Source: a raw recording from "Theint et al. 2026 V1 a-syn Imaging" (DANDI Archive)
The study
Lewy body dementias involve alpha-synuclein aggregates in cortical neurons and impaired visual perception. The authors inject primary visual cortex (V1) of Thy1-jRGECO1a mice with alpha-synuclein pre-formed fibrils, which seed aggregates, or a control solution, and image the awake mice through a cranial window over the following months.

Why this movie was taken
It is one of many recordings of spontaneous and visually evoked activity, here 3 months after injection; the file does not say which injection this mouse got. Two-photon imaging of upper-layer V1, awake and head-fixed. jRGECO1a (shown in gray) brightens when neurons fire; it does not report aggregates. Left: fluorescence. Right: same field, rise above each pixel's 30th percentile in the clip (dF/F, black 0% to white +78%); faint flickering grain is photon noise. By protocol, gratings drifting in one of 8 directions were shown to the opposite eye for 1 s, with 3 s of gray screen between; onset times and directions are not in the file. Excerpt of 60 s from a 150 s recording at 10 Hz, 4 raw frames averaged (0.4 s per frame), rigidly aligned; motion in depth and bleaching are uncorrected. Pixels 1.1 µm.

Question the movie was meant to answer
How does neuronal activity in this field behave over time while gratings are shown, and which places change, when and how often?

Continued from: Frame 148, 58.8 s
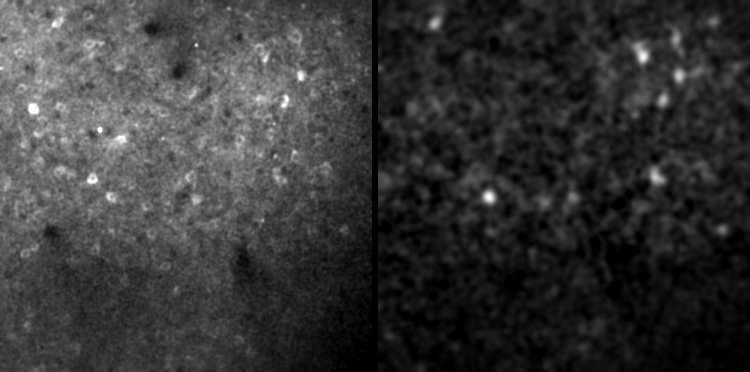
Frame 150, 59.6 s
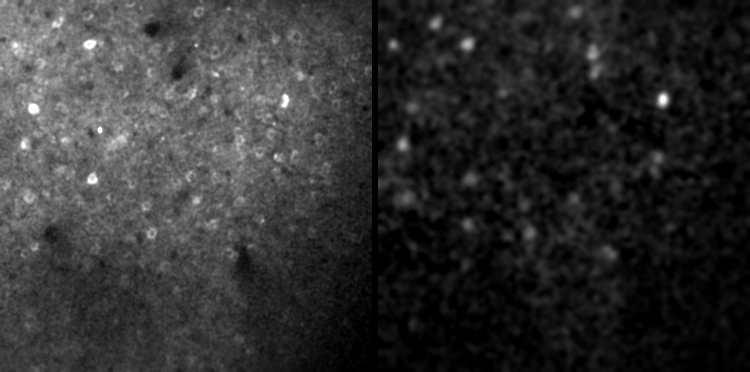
The broad rise levels off and begins to fade, so the growing shared input I suggested at 58.8 s has not continued to build. The neuropil changes little at 59.2 s and has dimmed by about a third now, to roughly 3–8% above baseline, while strong firing narrows to a few neurons. One upper-right neuron, already moderately raised, becomes intensely active at 59.2 s and remains the strongest cell. It stays bright while the neighbours above it fade away, so continued spiking there is likely. An upper-left neuron climbs to a sharp peak at 59.2 s and then falls by half, as expected from a brief burst and calcium clearance. A second, beside it, fires strongly from near baseline in one step and dims only partly, so it probably goes on spiking.

The neuron left of centre fades in two steps, to less than half of its signal above the surround at 59.2 s and close to baseline now. That course is typical of a burst followed by clearance, so it was probably firing rather than moving through the plane. A weak pair near upper centre and a left-edge cell are newly raised and may be starting to fire.

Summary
Thy1-jRGECO1a reports calcium entering mainly excitatory V1 neurons when they fire. Somata show each cell's output, while neuropil pools many dendrites and axons. In this field, small, changing groups of neurons fired for a second or so, separated by near-silence (including 0.8–2.0, 4.8–5.6, 16.8–17.2, 28.8–29.6, 36.8–37.6, 42.0, 44.8 and 48.8–50.0 s).

Activity took two forms. Neuropil rose broadly, by up to about 16%, with scattered somata (0, 3.6, 12.0, 20.4, 27.2, 32.4, 40.0 and 48.0 s), probably through shared visual or arousal-related input. Single neurons also fired over dark neuropil (13.6, 22.0, 26.0, 34.0, 41.2 s), probably spontaneously or from cell-specific input. Clear bursts came from the neuron just below centre at 50.4 and 57.6 s, each dimming stepwise in place.

The abrupt collapses (20.8, 40.8, 48.8 s) are compatible with firing simply stopping: the signal in Thy1-jRGECO1a V1 halves in 0.11–0.18 s [PMC6181368], and here strong somatic events typically kept 44% of their peak after 0.4 s and 9% after 0.8 s. Fixed bright specks blurred at 12.0 and 40.0 s, showing brief displacement, but not at the collapses, so depth motion probably explains little of the switching.

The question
Largely answered for when and where, not for tuning. Somatic events occurred across the field, lasting about 0.8 s in the median and 1.6 s or less in 90%. Of about 260 candidate sites, roughly two thirds were active more than once. Brightness followed the 4 s stimulus cycle, its strongest period: on average it climbed slowly, peaked near multiples of 4 s and fell from 7% above to 6% below its mean within 0.8 s. About a third of somatic events peaked in the first 0.8 s, against a fifth by chance. Individual cycles varied, and extra rises came between them (6.0, 25.6, 30.4, 45.6 s). Two other mice watching gratings also followed the cycle; this mouse facing a black screen did not a month later, and did so weakly at 6 months. Without onset times, directions or movement records, on and off responses and tuning cannot be identified, and one mouse of unknown injection says nothing about alpha-synuclein's effect.

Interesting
Some ensembles return: the cycles at 0 and 32, 4 and 36, 8 and 52, and 20 and 40 s share particular cells. This suits repeated grating directions, but the unequal lags argue against one fixed order of eight; a shuffled order is a guess. Stimulus logs would test it.

The mean cycle rises slowly and falls sharply, unlike a simple evoked response. Anticipation, arousal, or suppression at a stimulus change could shape it. Pupil and running records aligned to onsets would separate these.

A very bright compact spot in a left-of-centre soma stays in place while that soma flashes around it. It is probably sensor stored in lysosomes, known for jRGECO1a [PMC4846379]; it is not evidence of an alpha-synuclein aggregate. Two other constantly bright left-side somata do rise with the neuropil, so they may simply express more sensor.

The number of active cells tracks the neuropil closely (r = 0.83), yet a few neurons, including one below centre and a lower-left pair, light up when the field is silent. They may be inhibited by, or released after, the shared input. Other work finds V1 neuropil responses to gratings more reliable than those of neighbouring somata [PMC5519560].

